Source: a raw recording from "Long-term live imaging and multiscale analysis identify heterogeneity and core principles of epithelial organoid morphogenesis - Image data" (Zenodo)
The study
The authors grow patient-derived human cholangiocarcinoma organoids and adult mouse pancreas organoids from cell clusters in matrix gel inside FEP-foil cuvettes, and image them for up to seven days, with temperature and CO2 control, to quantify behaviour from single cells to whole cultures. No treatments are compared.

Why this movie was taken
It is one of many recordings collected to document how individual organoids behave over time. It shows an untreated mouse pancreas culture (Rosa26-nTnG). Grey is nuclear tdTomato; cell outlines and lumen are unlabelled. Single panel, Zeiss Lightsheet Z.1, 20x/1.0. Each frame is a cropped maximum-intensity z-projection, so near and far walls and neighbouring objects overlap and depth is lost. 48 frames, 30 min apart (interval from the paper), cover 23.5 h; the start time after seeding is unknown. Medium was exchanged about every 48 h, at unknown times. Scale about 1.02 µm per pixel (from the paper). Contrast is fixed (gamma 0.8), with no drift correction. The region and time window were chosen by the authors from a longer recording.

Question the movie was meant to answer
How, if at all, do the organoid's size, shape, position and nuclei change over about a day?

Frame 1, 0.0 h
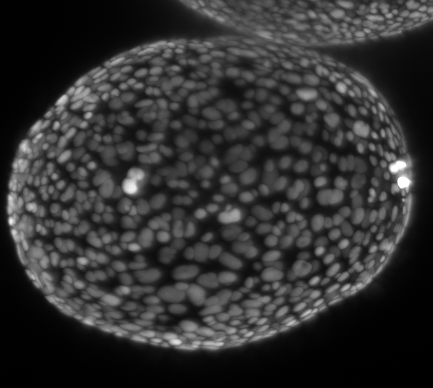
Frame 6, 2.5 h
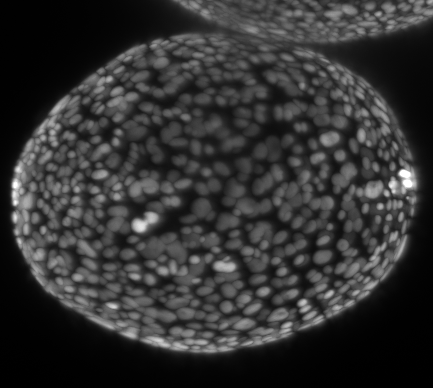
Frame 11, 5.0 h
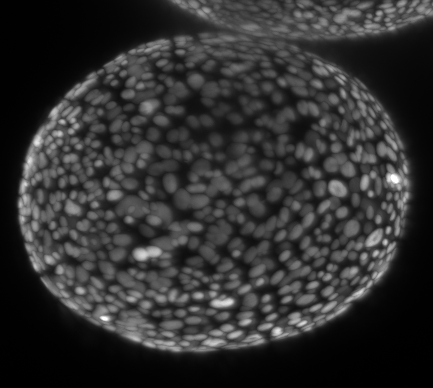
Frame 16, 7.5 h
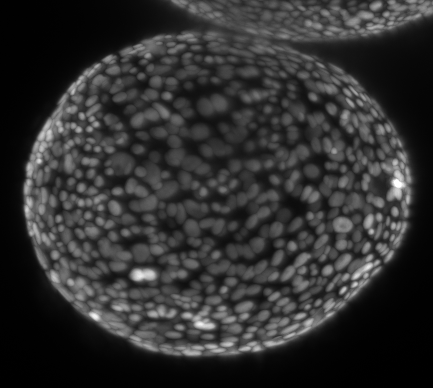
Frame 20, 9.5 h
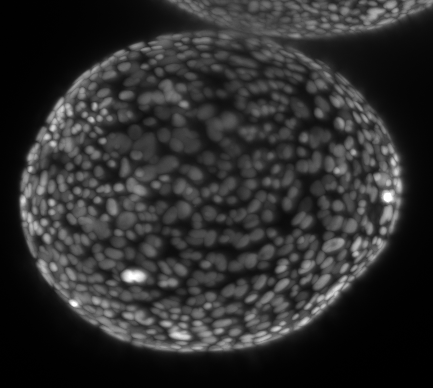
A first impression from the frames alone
The patch at the rotation pole seems to turn one way until about 14 h and then turns back while the rim keeps circulating. Seen: the long axis of the bright pair swings steadily in the sense of the epithelial spin, from steeply oblique at 0 h, to nearly parallel with the organoid's long axis at 6.5 h, to tilted past it at 12.5-14.5 h. By 16-16.5 h it has swung back to roughly parallel, and by 22-23.5 h it is tilted the opposite way again. The dimmer doublet beside it is roughly parallel with the long axis at 12-14.5 h, then tilts in the same backward sense and is steep by 20-21 h. The notes describe only the first swing and say circulation kept one sense throughout. Inference: if the pair marks a pole of rigid rotation, it should keep turning with the sheet. A backward turn shared by two neighbouring objects suggests that the cells there are sheared or counter-rotating, or that the axis has moved so that the pair lies on the other side of the pole. The reversal falls close to the slowing of the sheet and the reversal of the terminal body. Orientation is ambiguous around 19-20.5 h, and a change in local wall tilt could mimic some of it.

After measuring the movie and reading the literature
Two nuclear pairs turn back; their neighbourhood mostly does not
In a spinning mouse pancreas organoid, two bright pairs of nuclei swing back against the earlier turning direction after about 15 hours, but the ring of nuclei around them shows no lasting reversal and ends up turned slightly further the original way.

The test that would settle this, three-dimensional tracking, cannot be run: the file is a maximum projection, so a pair tilting in depth can look like a pair turning.

This organoid is a hollow ball whose epithelial sheet circulates mostly clockwise on screen and slows over the day. The question is whether the patch carrying a very bright nuclear pair turned with the sheet and then turned back.

The swings are real in both marked objects (2 of 2, one organoid). Two estimators agree that the pair's axis turned about 76 degrees clockwise by 15 h and about 28 back by 18.5 h. The first reader's account is incomplete: the pair then turned clockwise by 20 h and back again by 23 h. A nearby doublet turned counter-clockwise from about 15 h, by 80-90 degrees at the end, although its last angles are weak because its lobes nearly merge.

The inference that the patch turns back is not supported. With the pair masked, the surrounding nuclei turned 67-78 degrees clockwise in 14 h, close to the pair, so it was mainly carried by the sheet. In the next 4.5 h they turned a further 4-9 degrees clockwise, and 31 tracks give 10 degrees clockwise. Omitting any sector leaves the sign unchanged. The ring around the doublet is also clockwise. When I imposed a 28-degree reversal on the same frames, the method found it.

Some measurements go the other way. Between 13.5 and 16.5 h the innermost ring turned about 9 degrees counter-clockwise with the pair; the wider ring did so by only about 1, and both turned clockwise in 16.5-18.5 h while the pair kept swinging back. Neighbours on the right shifted counter-clockwise about the pair (8 tracks), and the bearing from pair to doublet also swung back by 16 degrees. A brief local turn or shear may therefore contribute, though an affine fit that includes shear predicts no lasting reversal.

The best reading is that, once the spin faded, individual rearrangement or tilt of two close nuclei dominated their apparent angle. The cause is untested. Such changes are not exceptional: close neighbours changed bearing as much relative to their surroundings in 1 of 17 cases here, 8 of 136 in mPO_07 and 22 of 93 in mPO_08, counts that are not independent.

The passages of the source paper that I read report rotation, with differences in speed and direction between organoids, but not this. Rocking and turning pairs are known from zebrafish hair cells (PMC10259515). What is left as new is small: whether the doublet truly rotates about its own centre in this tissue.

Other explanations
1. Sustained counter-rotation of the whole patch: about 0.03. Against: rings are net CW in every window and with every sector left out, and the imposed reversal was detected.
2. A brief, small turn back of the cells touching the pair (13.5-16.5 h), explaining the first third of its swing: about 0.12. For: innermost ring about 9 CCW. Against: absent in the wider ring (about 1 CCW), and does not explain 16.5-18.5 h.
3. Pole migration across the pair: about 0.04. For: the pair nearly stops. Against: rigid rotation would turn pair and neighbours alike.
4. Local shear as main cause: about 0.13. For: opposite bearing changes by sector and the swinging pair-to-doublet bearing. Against: the affine fit, which includes shear, predicts -19 to -33 at the end against +14 seen. Only 8 right-hand tracks.
5. Projection: the authors' maximum projection removes depth, so pure tilt or two overlapping nuclei can produce such swings; it is contained in the best explanation and cannot be separated from in-plane turning. Far-wall nuclei may also enter the rings.
6. Saturation, fitting or drift artefact: about 0.03 for the first reversal (two estimators, eight frames); likelier for the 19 h jump and the final doublet angle.

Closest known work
Nearest opened: PMC10259515 (passages), zebrafish neuromast sibling hair-cell pairs rotating about their centre in either direction, rocking without net inversion, and wobbling. Same: close pairs changing orientation separately from surrounding cells, back and forth. Different: identified siblings with cell outlines; here identity and 3D turning are unknown. Left as new: only the setting (2 pairs in 1 pancreas organoid as the sheet slows).
PMC7903752 (opened, passages): same dataset; coherent rotation, no pair-level reversal in the passages read.
Works the source cites on rotating acini and gastric organoids were not opened. Other searches gave nothing closer; the search is limited to open titles and abstracts.

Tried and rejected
Sustained patch counter-rotation and pole migration. Single-nucleus control kept only 10/55, 35/45 and 6/17 tracks and excluded jumps over 35 deg per frame, so it is a rough noise scale; the close-pair control kept 76/140, 137/140 and 134/140 tracks but pairs share nuclei, so its counts are not independent. Not done: 3D rigid-body fit (no depth), near/far wall separation, link to the terminal body's reversal, mPO_09 (early, saturated).

